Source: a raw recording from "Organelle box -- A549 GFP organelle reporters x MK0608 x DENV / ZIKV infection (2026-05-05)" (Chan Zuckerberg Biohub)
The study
Live human lung adenocarcinoma A549 cells, each well carrying one GFP organelle marker and one mCherry virus reporter, are filmed in 3D with or without dengue or Zika virus, and with MK-0608 (an inhibitor of viral genome replication) or its solvent DMSO.

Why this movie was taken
It is one of 16 fields of well C2, the uninfected, DMSO (vehicle) condition; fields may overlap and are not independent replicates. Top left: GFP-TOMM20, mitochondrial outer membrane. Top right: label-free phase, one plane. Bottom left: mCherry pAL40, a dengue infection sensor; from general knowledge, such sensors are anchored in the endoplasmic reticulum and move into the nucleus when cut by the viral protease. Bottom right: merge, GFP green, mCherry magenta. Spinning-disk confocal, 0.353 µm per pixel; four frames, at 0, 6, 12 and 18 h after the first, so cells can move, divide or detach unseen. GFP is a maximum projection that may not span the whole cell depth. Fluorescence is reduced in size, shown at gamma 0.7 with fixed contrast, and can saturate; bleaching, drift and focus are uncorrected.

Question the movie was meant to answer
Without virus or drug, how do the mitochondria, the sensor's location and brightness, and the cells' number and shape compare across 18 h?

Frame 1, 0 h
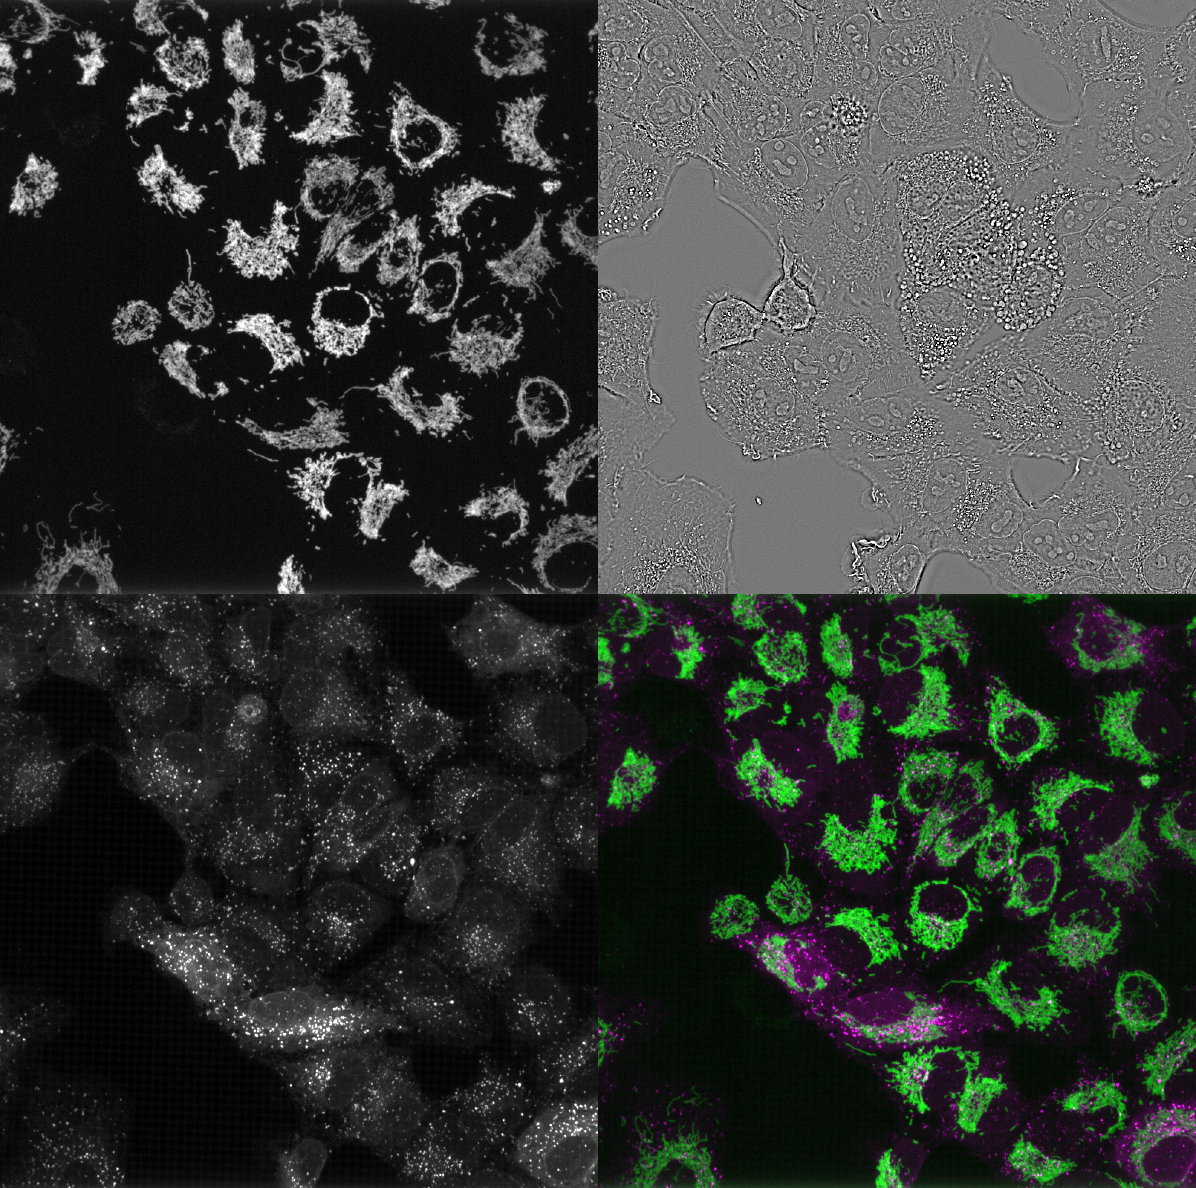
These A549 cells form an epithelial sheet that is not quite confluent, with bare substrate over about 15% of the field. Most cells carry both reporters, but a few, including some bordering the widest gap, are nearly dark in both, so fluorescence alone undercounts cells and exaggerates the gaps. GFP-TOMM20 sits in the mitochondrial outer membrane, where TOMM20 normally receives proteins for import, so it outlines the network that fusion, fission and microtubule transport continually reshape. The pAL40 sensor should stay tethered in the ER unless dengue protease cuts it and frees its mCherry to enter the nucleus, as in similar ER-anchored sensors [PMC9640912]. With no virus and only DMSO, this field sets the baseline: how much organelles, sensor and cell number drift in 18 h on their own.

The cells look healthy at the start. Most are spread flat with distinct nucleoli, and their mitochondria form dense tubular networks, ringing the nucleus or massed on one side, with a few tubules reaching outward. Two small, compact cells touching at the gap edge, each with a ball of mitochondria, are probably recent daughters of a division. A central group is packed with refractile granules, possibly lipid droplets or the lamellar bodies known in A549 cells, yet its mitochondria remain filamentous.

Sensor level varies widely between cells. It appears as faint cytoplasmic haze plus many puncta, perhaps lysosomes or aggregates, and most nuclei are not enriched. A few bright cells have diffuse signal over the nucleus, still weaker than in their cytoplasm, which without virus probably reflects expression level or cell thickness rather than cleavage.

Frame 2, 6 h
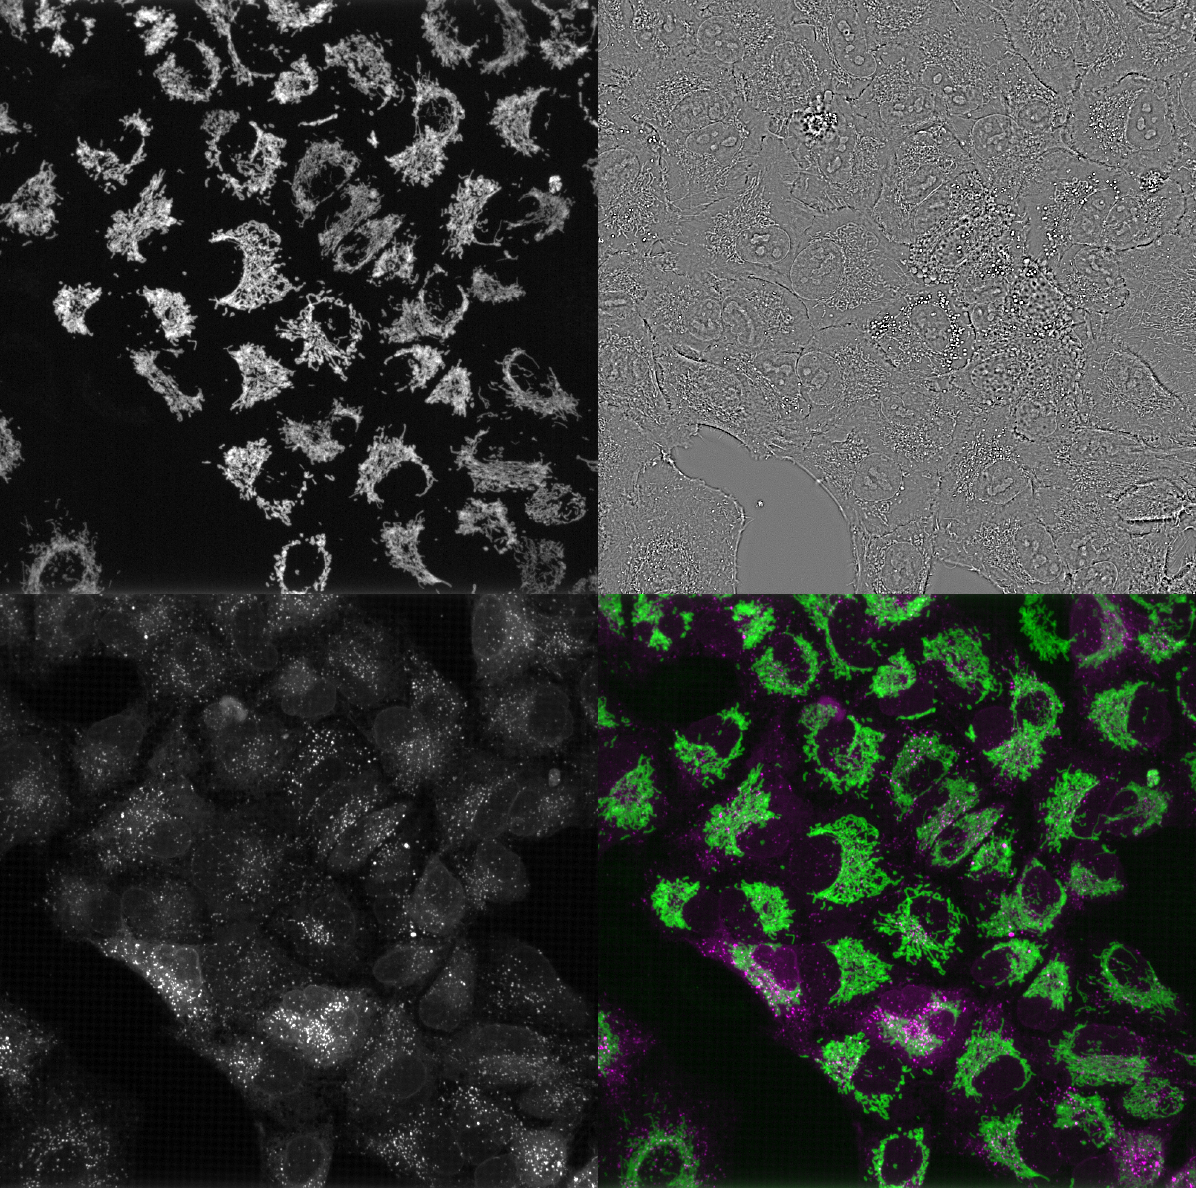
The sheet has spread and migrated into its own free space: bare substrate has fallen from about 15% to 5% of the field, leaving mainly one opening near the large flat cell. The cells nearly dark in both reporters take part in this closure, so dark fluorescence still cannot be read as empty substrate.

The compact pair has probably flattened into two neighbours with side-massed mitochondria, as expected when daughters respread after division. A new pair of smaller adjoining cells beyond the granular group may reflect another division, unseen in the 6 h gap. Mitochondria remain filamentous, though rearranged around nuclei, so nothing suggests widespread fragmentation. The central granules persist but are already fewer or less refractile, through dispersal, consumption or focus. The rounded, blebbed refractile body among the upper cells may be a dying cell or its remnant.

The sensor remains punctate and uneven. Faint signal over some nuclei persists without clear new enrichment. The brightest puncta are about a quarter fewer while the cytoplasmic haze has not fallen, so uniform bleaching alone does not explain the loss easily; turnover or focus may contribute.

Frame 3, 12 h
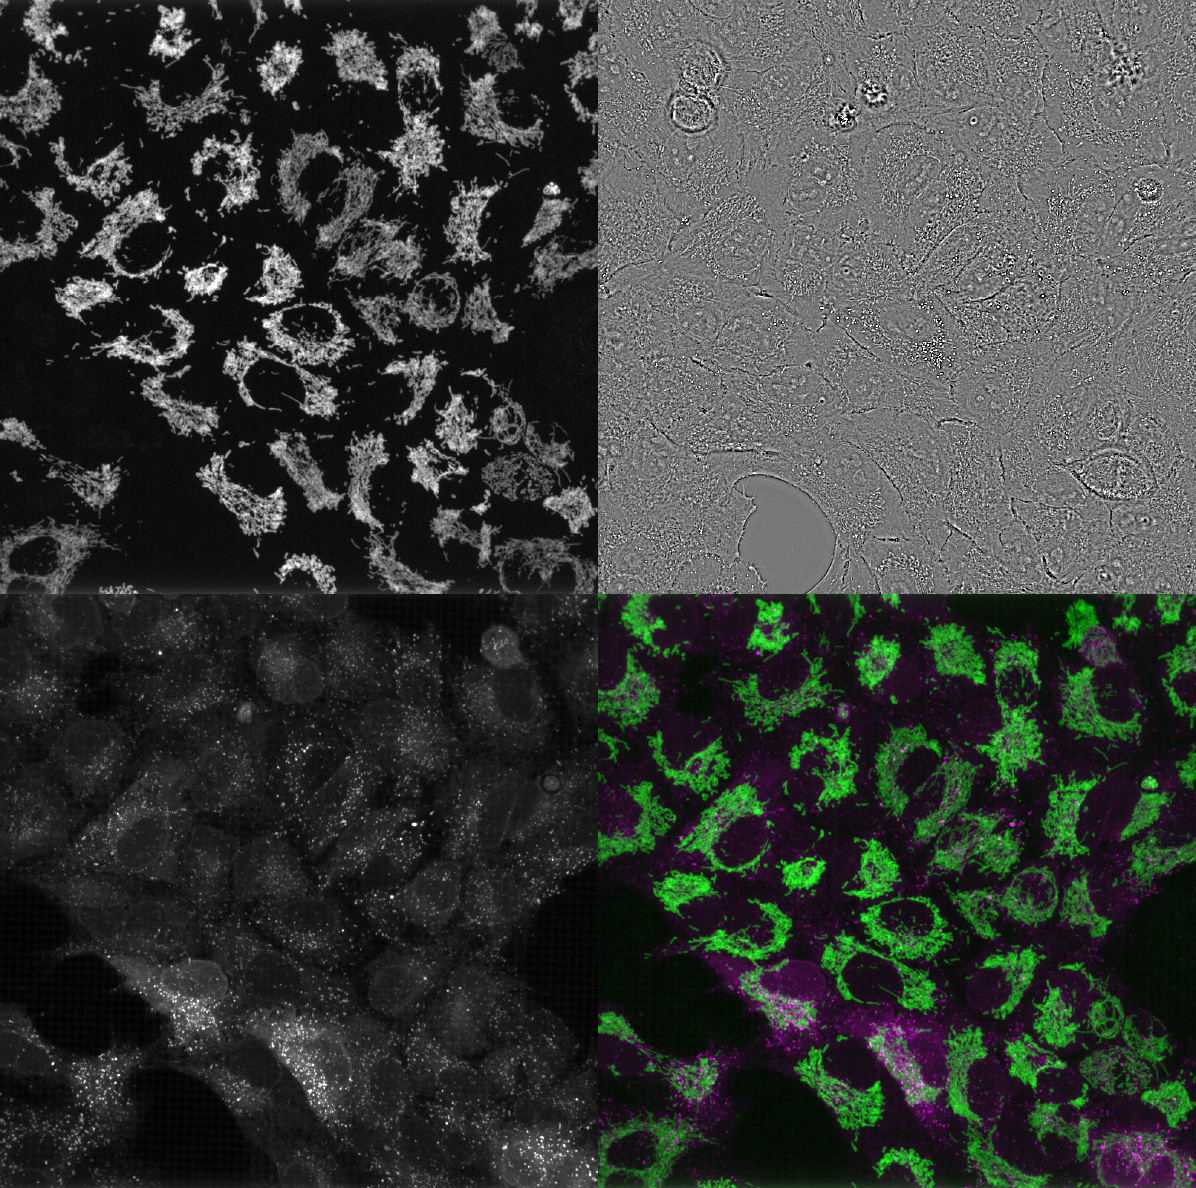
The sheet keeps closing its free space by spreading and migrating: only one small, smooth-edged opening, about 2% of the field, remains beside the large flat cell. Growth also contributes. Two rounded, touching cells near the upper edge of the field are probably daughters of a recent division, and being nearly dark in both reporters they would be missed by counting fluorescent cells. Near the opposite, lower corner a thick, lens-shaped cell is probably in metaphase: a narrow midline bar excludes both the sensor and the mitochondria, as a chromosome plate would, and its mitochondria are dim, short and scattered through the cell.

Reporter-bearing cells have moved into the area near the large flat cell that dark cells previously filled. Outside that dividing cell, mitochondria stay tubular while wrapping or massing beside nuclei. The central granules are much sparser, through dispersal, turnover or a shift in focus.

Refractile bodies among the upper cells suggest a little death. One small body carrying both reporters, beside a right-hand cell, now lies in a dark halo within the surrounding sensor haze, so a neighbour may be enclosing it. Near the top, a sensor-bearing cell has become a compact ball beside coarse granules; its mitochondria are dim but still filamentous, so it could be rounding for division rather than dying.

The sensor stays mostly punctate. Diffuse signal over the nucleus of the brightest cells is no higher than in the bright cell at 0 h and stays below their cytoplasm, which without viral protease probably reflects high expression or overlying ER.

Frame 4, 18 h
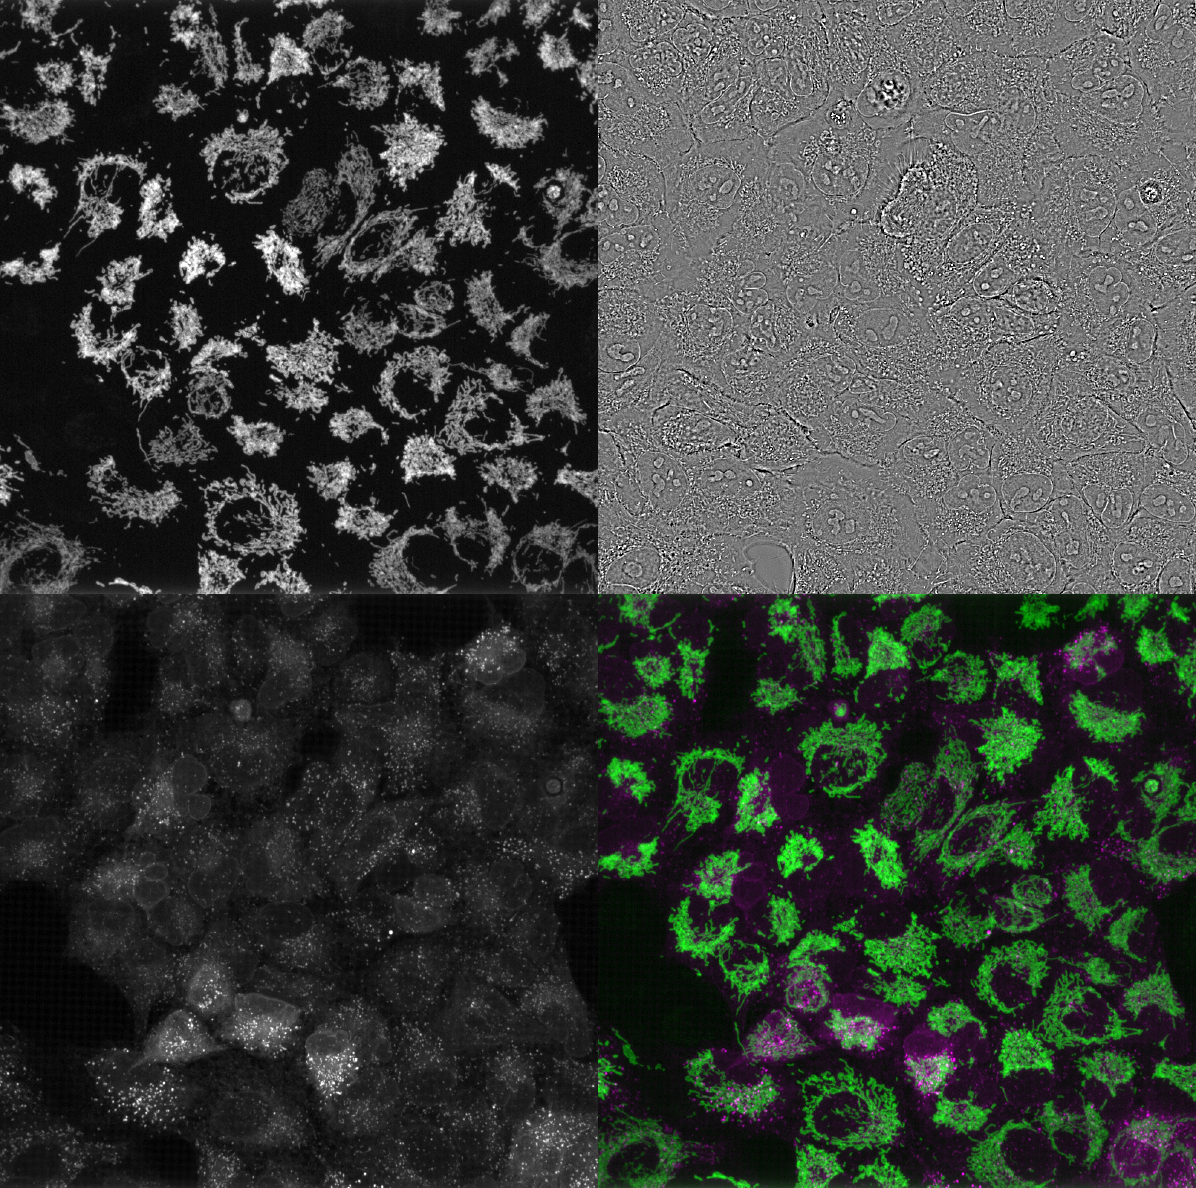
The sheet is now growing as well as spreading. Many cells are smaller and more closely packed, often in adjoining pairs with compact mitochondrial masses, and the last opening is almost closed, at about 0.3% of the field. Where two neighbours carried the brightest sensor at 12 h, four cells of roughly half the size now sit. Their summed sensor signal and area are close to those of the two earlier cells, as expected if both divided and shared out the reporter, though migration could contribute. The rounded dark pair has gone, and two adjacent nuclei lie in the dark patch there, so the daughters have probably respread. The cell that looked to be in metaphase is gone too, and only interphase cells occupy its place.

In the granular region, one cell has drawn in to a thick, ruffled edge trailing fine retraction fibres. Its dimmer mitochondria remain filamentous, so this looks like contraction or movement. Granules stay sparse although this plane is sharply focused, so focus alone does not explain their loss.

Refractile bodies persist, suggesting limited cell death, and the small double-labelled body now sits in a clear halo among a neighbour's mitochondria, consistent with engulfment. The compact sensor-bearing cell near the top is replaced by a flatter, equally bright one with puncta and two nuclear outlines, so division is more likely than death.

Mitochondria are still mostly tubular. The sensor faintly rims some nuclei, as expected for ER, and haze over a few bright nuclei has not risen since 0 h, which gives no sign of cleavage.

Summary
In an uninfected A549 sheet, migration, spreading and division fill free space while mitochondria keep rearranging. Bare substrate fell from about 15% of the field at 0 h to 5% at 6 h, 2% at 12 h and 0.3% at 18 h. Some closure came from cells nearly dark in both reporters. Compact pairs (0 h, 6 h), a rounded dark pair and a probable metaphase cell (12 h) suggest divisions, and by 18 h the cells were smaller and more crowded. A few refractile bodies throughout suggest limited death.

GFP-TOMM20 marked tubular networks that ringed nuclei or massed beside them in every frame, as expected when fusion, fission and microtubule transport stay in balance; only the probable metaphase cell had short, scattered mitochondria. The pAL40 sensor stayed mainly as cytoplasmic puncta and haze with faint nuclear rims, consistent with ER tethering without viral protease. Granules in the central cells thinned from 6 h and stayed sparse, and one cell there had contracted by 18 h.

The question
Partly answered. All four frames show mostly filamentous mitochondria without general fragmentation, though more compact masses appear at 18 h as cells crowd. The sensor remains largely cytoplasmic. Haze over a few bright nuclei stays below their cytoplasm and does not rise from 0 to 18 h, so it is not cleavage building up; thickness and overlying ER could produce it. The brightest puncta fall by more than half over 18 h while the haze does not. Other fields of this well and one MK-0608 field also lose bright puncta, so the loss is not peculiar to this field; turnover, bleaching or focus could each contribute. By eye, GFP-bearing cells rise from roughly 40–45 to 65–70 including those cut by the edge, mixing division with migration and missing dark cells. Other fields of this well also fill in and gain GFP-bearing cells. Shape shifts from spread to smaller and packed. Infection or drug effects need the matched wells.

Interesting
1. A round body about 6 µm across, carrying both reporters, sits beside one right-hand cell from 0 h. A dark halo surrounds it in the sensor image by 12 h, and by 18 h that halo lies among the cell's mitochondria. A neighbour is probably engulfing a dead-cell fragment, as airway epithelial cells can do [PMC7448217]. Confidence is moderate, because projection could still overlay them. Z-slices, faster imaging and lysosome and phosphatidylserine markers would test this.

2. Several central granular cells have dimmer, finer mitochondria than their neighbours, and similarly dim cells persist there to 18 h. Another granular cell beside them has ordinary bright mitochondria, so granules and dimness are probably not directly linked. The dim cells could be a related lineage with lower reporter expression, a different metabolic state, or partly outside the imaged depth. Lineage tracking, TOMM20 antibody, and lipid-droplet and lamellar-body stains would help.

3. The sensor forms many puncta without virus. Red proteins such as mCherry resist lysosomal proteases and can build up after being cut from their partner [PMC10085801], so puncta may be mCherry left in lysosomes after ER turnover. The two brightest cells appear to become four, each about half as large, with nearly the same total signal, so brightness is probably inherited. Confidence is moderate for both. LAMP1 co-imaging, lysosomal inhibition and tracking every few minutes could test them.

